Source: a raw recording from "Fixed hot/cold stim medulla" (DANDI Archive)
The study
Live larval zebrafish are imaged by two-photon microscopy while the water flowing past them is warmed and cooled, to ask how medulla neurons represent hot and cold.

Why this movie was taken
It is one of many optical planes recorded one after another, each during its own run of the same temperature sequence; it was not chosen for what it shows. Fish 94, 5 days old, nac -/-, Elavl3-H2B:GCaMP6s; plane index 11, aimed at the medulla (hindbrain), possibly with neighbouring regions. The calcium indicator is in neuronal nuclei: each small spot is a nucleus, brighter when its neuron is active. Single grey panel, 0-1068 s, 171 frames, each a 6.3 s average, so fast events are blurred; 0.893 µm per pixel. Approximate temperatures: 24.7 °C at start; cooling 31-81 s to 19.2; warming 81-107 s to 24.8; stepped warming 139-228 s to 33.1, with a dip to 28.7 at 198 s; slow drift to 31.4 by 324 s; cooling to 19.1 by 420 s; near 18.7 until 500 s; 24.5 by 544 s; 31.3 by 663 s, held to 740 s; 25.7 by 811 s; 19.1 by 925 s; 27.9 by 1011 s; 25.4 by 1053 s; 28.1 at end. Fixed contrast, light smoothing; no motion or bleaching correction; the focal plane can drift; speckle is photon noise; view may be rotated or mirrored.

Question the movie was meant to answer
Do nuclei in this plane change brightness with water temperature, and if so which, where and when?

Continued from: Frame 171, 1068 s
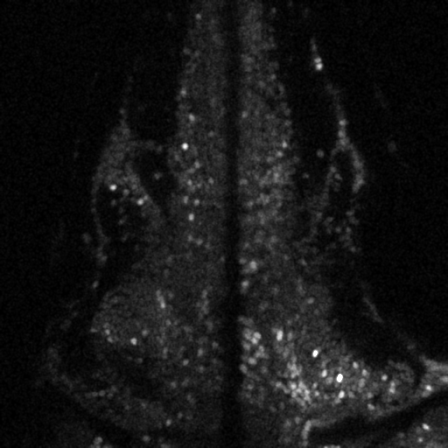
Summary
In other larval zebrafish work, sensory neurons relay water temperature to hindbrain circuits that guide swimming. Here, spiking-related calcium reaches the nucleus and brightens H2B-GCaMP6s, so each nucleus gives a slow readout of its neuron's activity.

Cooling recruited many hindbrain neurons: the narrow region and lateral cells by 57-75 s, both halves by 371-408 s, a patchier lateral set at 785-804 s, and both halves again by 924 s. The lateral set fell quiet when cooling nearly stalled (811-870 s) and returned when it resumed. Much of this activity fell on rewarming, or faded while the water stayed cold (440-496 and 930-967 s), which fits adaptation or sensitivity to falling temperature. A smaller set, including many narrow-region nuclei, held through both cold plateaus and dropped when rewarming began.

Warming was accompanied by activity in smaller lateral groups, mainly in one half. One tight lateral site was bright in every warm episode (151-302, 534-685, 722-748 and 1011-1062 s) and dim in the coldest spells. A brief two-sided burst at 132-138 s, near 24.8 °C, came with a 2-3 µm slip of the tissue and was probably a swim or struggle. Slow depth drift also exposed new cells. It followed nearly the same course in a separate run at the next plane of this fish, so it is largely tied to the temperature sequence itself.

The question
Partly. Many nuclei change brightness with temperature, most convincingly during cooling: they brighten in the narrow region and both lateral wide regions (57-75, 371-408, 924 s), then dim on rewarming by 94-107 and 993 s, or earlier during the cold plateaus. Cooling-linked rises of similar timing occur in a deeper-numbered plane of this fish and in another larva. The 408 s frame shows this broad, two-sided recruitment best.

Warm-associated activity is plausible in the lateral wide region of one half. Its main site was dim at 113-119 s and bright at 151 s in views with closely similar ear tissue, so depth alone does not explain it. It does not simply report temperature, because it was dim near 24.8 °C after the first rewarming but bright near 25 °C at 553-610 s, and a spot at the same site also lit during cooling (364-396, 785-804 s). Stimulus-linked depth drift, unrecorded swimming and differing single ramps prevent secure assignment of individual nuclei, or full separation of temperature level, rate, adaptation and movement. Swimming is a real concern: in freely swimming larvae the mean interval between bouts lengthens from 1.0 s at 26 °C to 1.4 s at 18 °C [PMC8456632]. The cells' anatomical identity also remains unverified.

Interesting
1. Warm-associated groups recur in the same half, whereas cooling engages both. The next plane of this fish shows the same bias, but it shares any tilt. This could mean lateralised heat processing or biased turning, but a tilted plane is at least as likely. Confidence is low. Volumetric imaging of several fish, registered to a brain atlas with tail tracking, would test it.

2. Narrow-region nuclei held nearly steady through the first long cold plateau and dropped within about 10-20 s of rewarming, and a similar set did so after 973 s. They could report cold level while lateral cells report cooling. The compact cluster's core is less clear: it dimmed but recovered during the first rewarming (509-528 s), stayed bright near 25-28 °C, and collapsed by 993 s in the last one, when depth was also changing. Confidence is moderate for the narrow-region set and low for the core. Repeated cold steps of different lengths and rates, with depth correction, would separate these.

3. Cells near the ear were strikingly bright during cooling at 408 s. They might be thermosensitive ganglion neurons, or cells driven by water flow or movement, but depth shifts also expose them. Confidence is low. Ganglion-specific labels, a depth stack and constant-temperature flow controls would identify them and their drive.

